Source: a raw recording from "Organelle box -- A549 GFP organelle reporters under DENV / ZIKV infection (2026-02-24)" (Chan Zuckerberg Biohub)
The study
Live A549 human lung adenocarcinoma cells, each well carrying one GFP-tagged organelle marker (MAP4, TOMM70, VPS35, ATG101, RAB11A or PEX3), were imaged in 3D every 6 h on a spinning-disk confocal in four conditions: two uninfected replicate wells, Dengue virus and Zika virus. The collection allows organelles to be compared with and without infection.

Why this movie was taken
It is one field of an uninfected control well (B6) for the PEX3 marker, one of 17 control fields in wells A6 and B6; 9 Dengue and 9 Zika fields share its layout and fixed contrast. Left: GFP-tagged PEX3, marking peroxisomes, as the archive's maximum projection, which may not span the cells' whole depth; reduced in size, gamma 0.7, brightest parts can saturate. Right: label-free phase of the same field, one plane, reconstructed from brightfield. Scale 0.352 µm per pixel. Only 4 frames, at 0, 6, 12 and 18 h after the first; cells can move, divide or detach unseen between them. No virus was added to this well. No correction for bleaching, drift or focus was added. Fields of one well may overlap and are not independent replicates. The field was not chosen for what it shows.

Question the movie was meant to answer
In uninfected cells, what are the number, brightness and distribution of PEX3-marked peroxisomes and the shape and density of the cells, and do any of these change over 18 h?

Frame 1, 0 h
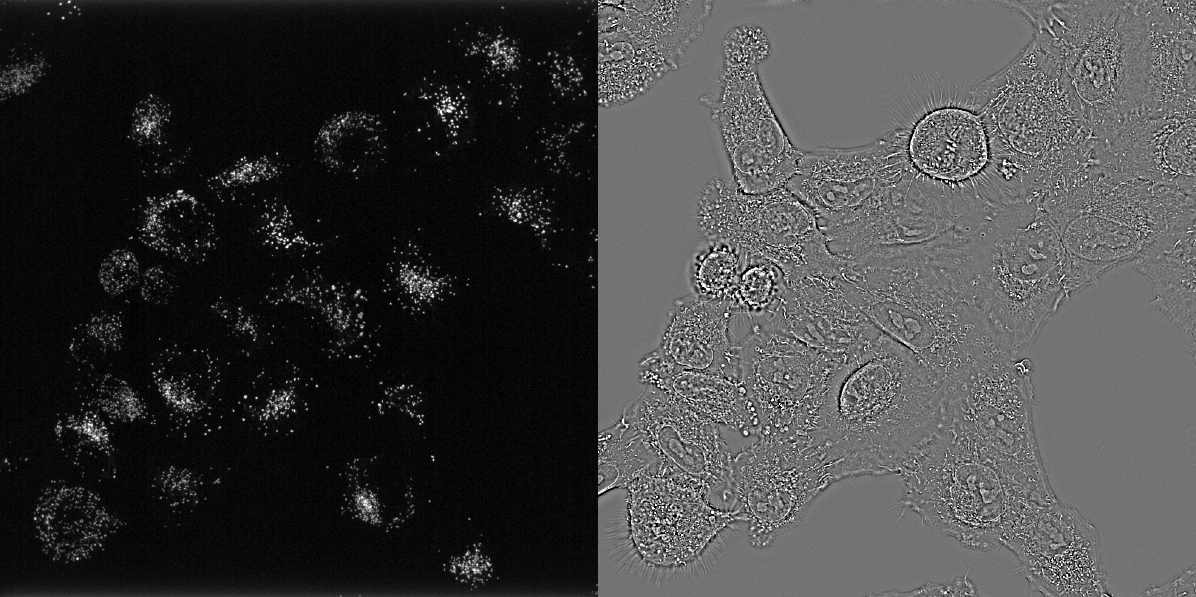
These A549 cells, a lung adenocarcinoma line with alveolar epithelial features, are growing as a sub-confluent, interphase-dominated sheet, each with many separate peroxisomes. PEX3 sits in the peroxisome membrane and docks PEX19, which delivers newly made membrane proteins. Peroxisomes shorten very-long-chain fatty acids, make ether-lipid precursors, break down hydrogen peroxide and host MAVS antiviral signalling. In other work, flavivirus capsid proteins bind PEX19 and peroxisome numbers fall, although in A549 cells Zika capsid lowered them even when it could not bind PEX19 [PMC8874546]. This uninfected field helps set the baseline for number, brightness and placement.

Most cells are flat, with visible nuclei and nucleoli, and border open substrate where they could still spread. Their PEX3 appears as discrete puncta with little diffuse signal, as expected if the protein is mostly in peroxisome membranes. The puncta often crowd on one side of the nucleus and thin outward, probably because microtubules radiating from near the centrosome position them. Brightness differs between neighbours, which could reflect expression, peroxisome load or cell height.

One rounded cell holds retraction fibres and a central bar of material resembling a metaphase plate; its puncta lie mostly around that centre, so it is probably in mitosis. Another rounding cell at the sheet's edge has evenly dispersed puncta. A small rounded pair could be recent daughters or unhealthy cells.

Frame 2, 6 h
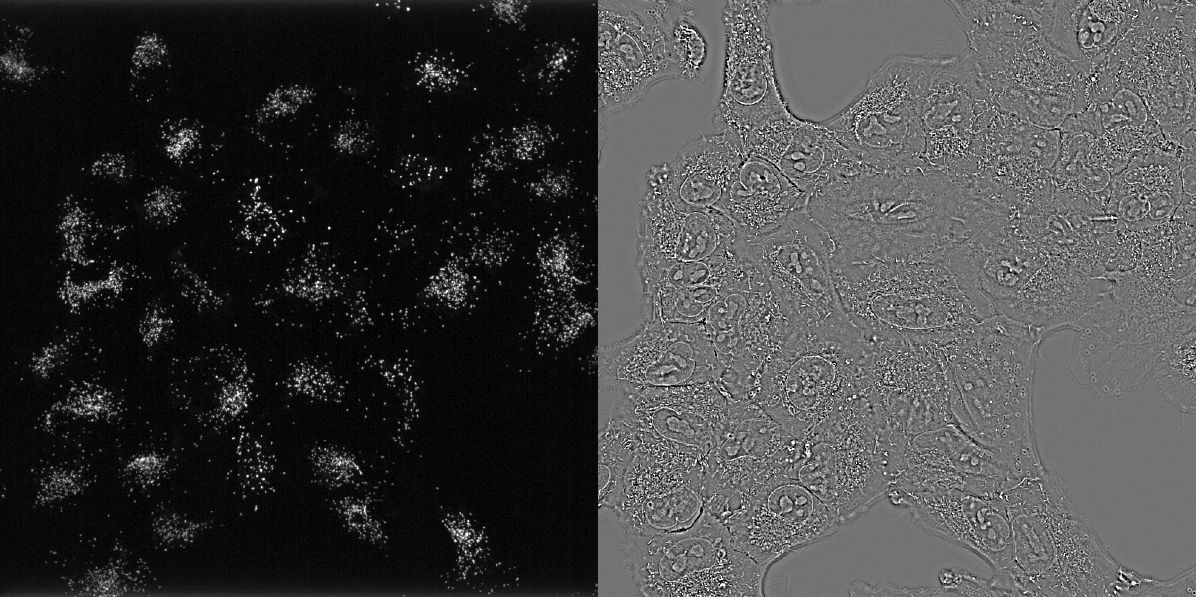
The sheet is growing and filling open substrate: cells now cover about 83% of the field, up from about 69%, with more nuclei and narrower gaps. Division, spreading and migration into the field could all contribute. Where the probable metaphase cell stood, two flat neighbouring cells now lie side by side, each with its own cluster of puncta, probably its daughters re-adhered after mitosis. Near the former small rounded pair, two small nuclei sit against each other with PEX3 puncta packed between them. They could be that pair re-spread as daughters, which favours division over death, but unseen detachment remains possible. The edge cell has also given way to flat cells.

PEX3 remains in discrete puncta, mostly gathered beside nuclei, so individual cells keep many peroxisomes while the population expands. More puncta are resolved in the field, with no change in their typical brightness. Dividing cells must share out these organelles, and growth and fission would then restore their number; neither step is resolved here.

One broad, flat cell in the interior keeps its widely spaced, bright puncta, mostly toward the same end of its nucleus as before, suggesting a lasting cell-to-cell difference. Nothing indicates widespread peroxisome loss, but growth and closer packing are already changing the uninfected baseline.

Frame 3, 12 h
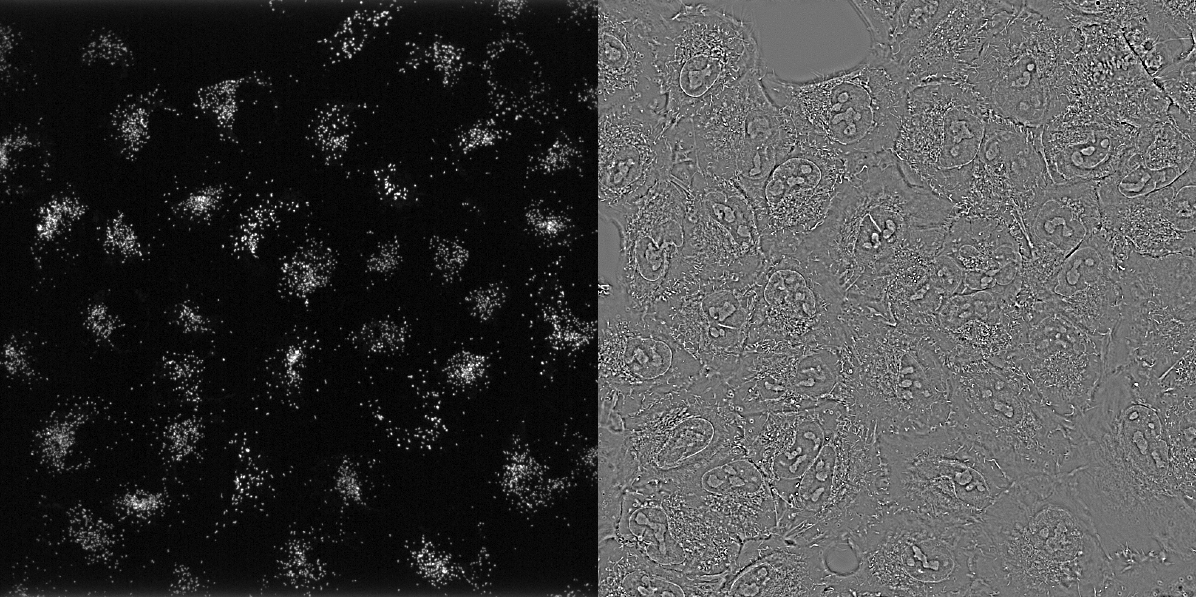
The cells have nearly closed the sheet, covering about 98% of the field: the large openings along both sides and below are now covered, leaving mainly one gap at the upper margin and small holes. Flat, thin cells occupy the former openings, so spreading and migration probably did much of the closing, with division adding cells. No cell is clearly rounded, but one thick, granular cell near the top right shows a bar of strand-like material and no nuclear outline. Its dim puncta lie in a ring around that bar, so it is probably in metaphase while still fairly flat among its neighbours.

The peroxisomes remain numerous and discrete, with no widespread dimming or diffuse PEX3. Near the former left edge, the puncta that lay beside and between closely packed nuclei have given way to separate compact clusters, one per nucleus. Daughters moving apart and microtubule arrays reorienting could both do this, though individual cells cannot be followed with certainty.

The interior cell with widely spaced, bright puncta is probably still recognisable, supporting a lasting difference. It is less spread and its nucleus has become more compact, yet its puncta still lie mostly on the same side of the nucleus, now curving partly around it. Its peroxisomes thus kept their polarity through a marked change of cell shape. Several other cells also carry unusually bright puncta.

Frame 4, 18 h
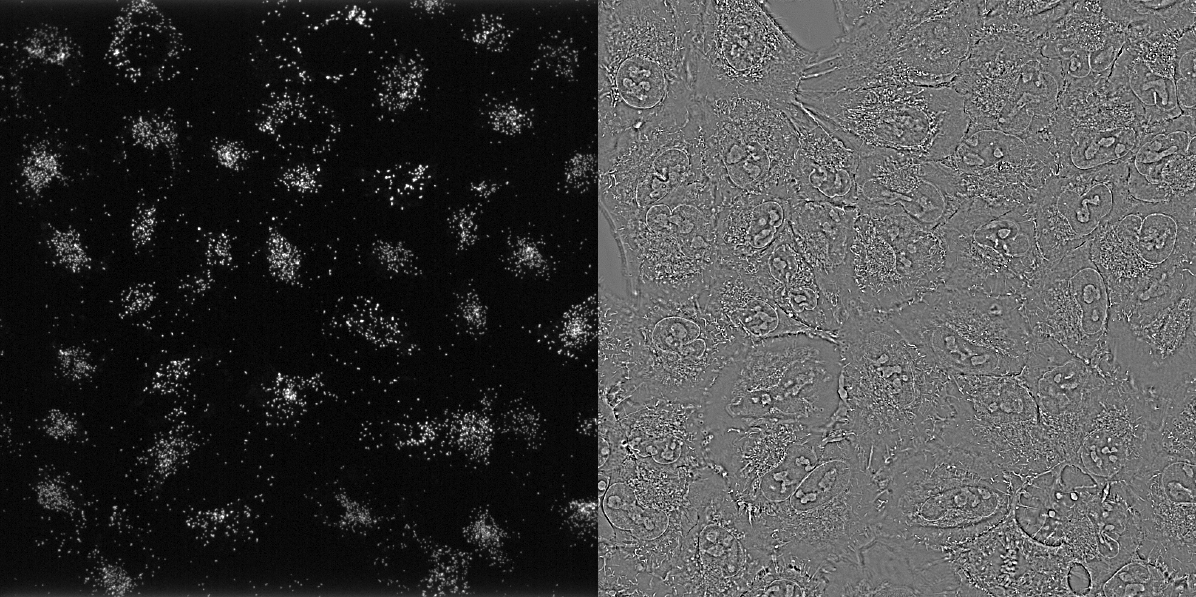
The cells have almost finished closing the sheet and are now repacking within it. The upper gap has shrunk to roughly a quarter of its area between cells with taut, drawn-out edges, while a small opening at the left margin keeps about the same size but changes outline, so cells are probably still spreading and pulling on neighbours.

Division also probably continues in the crowd. No cell is clearly rounded, but a thick, granular cell near the lower margin holds a bar of strand-like material with a clear zone on each side and no nuclear outline, resembling a flattened metaphase cell; its puncta avoid the bar. Near where a similar bar stood 6 h earlier, two small nuclei now abut beside one cluster of puncta and could be its daughters. Two more small adjacent nuclei left of centre, each beside a modest cluster, could be another pair, but neither division was seen.

PEX3 remains in many discrete puncta, without widespread dimming or a diffuse pool, so peroxisomes persist through 18 h of growth. Many form compact clusters beside nuclei, whereas in several cells near the upper gap they encircle the nucleus. A cell right of centre still has a few very bright, well-separated puncta where a similar cell lay before, probably the same one. The uninfected baseline is therefore a stable punctate pattern with variable placement; constant peroxisome number per cell would need counting.

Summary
Uninfected A549 cells divide, spread and crawl into open substrate while each keeps a population of separate peroxisomes. PEX3 marks their membranes, where it docks PEX19 for membrane-protein insertion. At 0 h the sheet has wide openings, one rounded cell probably in metaphase, another rounding cell at the edge, and a small rounded pair. By 6 h flat cells occupy those places and the sheet is denser, consistent with mitotic cells re-adhering. By 12 h thin cells have covered most openings, and by 18 h the upper gap has shrunk further while cells repack. A flat, metaphase-like cell is present at 12 h and another at 18 h, so division probably continues in the crowded sheet, though no division was followed from start to finish.

Throughout, PEX3 stays in discrete puncta, often beside the nucleus and sometimes around it. Microtubules probably set this placement, and puncta are redistributed in some cells but keep their side of the nucleus in others. Growth and fission of peroxisomes probably keep pace with the growing population, but neither is resolved.

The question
The movie answers this partly. All four frames show many discrete PEX3-marked peroxisomes in most cells. Resolved puncta in the field rise from about 1,700 to 2,700 as cells accumulate, and their typical brightness stays flat. No diffuse pool appears, although a faint one could fall below the display's black point. Brightness differs between neighbours more than it changes with time. Distribution varies from compact juxtanuclear clusters to rings and scattered puncta; compact clusters are common at 12 and 18 h. Cell cover rises from about 69% to 83%, 98% and 99% of the field, so most filling occurs by 12 h, as a gapped sheet becomes a nearly continuous flat one. Peroxisome number per cell is not settled: puncta overlap, the projection may miss depth, bright ones may saturate, and bleaching is uncorrected. One field cannot represent the well.

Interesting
1. A few cells carry unusually bright, well-separated puncta. One interior cell probably keeps them from 0 to 12 h, and a cell right of centre probably does so from 6 to 18 h, its median punctum about twice the field's in intensity. They could have larger peroxisomes because fission is low, or more tagged PEX3 per peroxisome. The brightness difference is clear, its cause and the cells' continuity less so. Test with frequent tracking, PMP70 or catalase staining, and DRP1 or PEX11β perturbation.

2. In three probable metaphase cells, one rounded at 0 h and flat ones at 12 and 18 h, puncta avoid the central bar rather than forming one compact cluster beside it. In HeLa and HEK293 cells, peroxisomes gather at the spindle poles and are shared equally [PMC2633614]; no tight polar clusters are obvious here. The spindle may simply exclude them, still giving both daughters a share. Moderately sure of the pattern, unsure of the purpose. Test with minute-scale 3D imaging of DNA, tulubin-labelled spindles and PEX3, counting puncta in both daughters.

3. Several nuclei at 18 h look deeply lobed or closely paired. They could reflect recent division, failed cytokinesis, nuclear deformation in crowded cells, or overlapping neighbours. Low confidence in one phase plane. Test with DNA, lamin and membrane labels, and ask whether peroxisome load scales with DNA content.

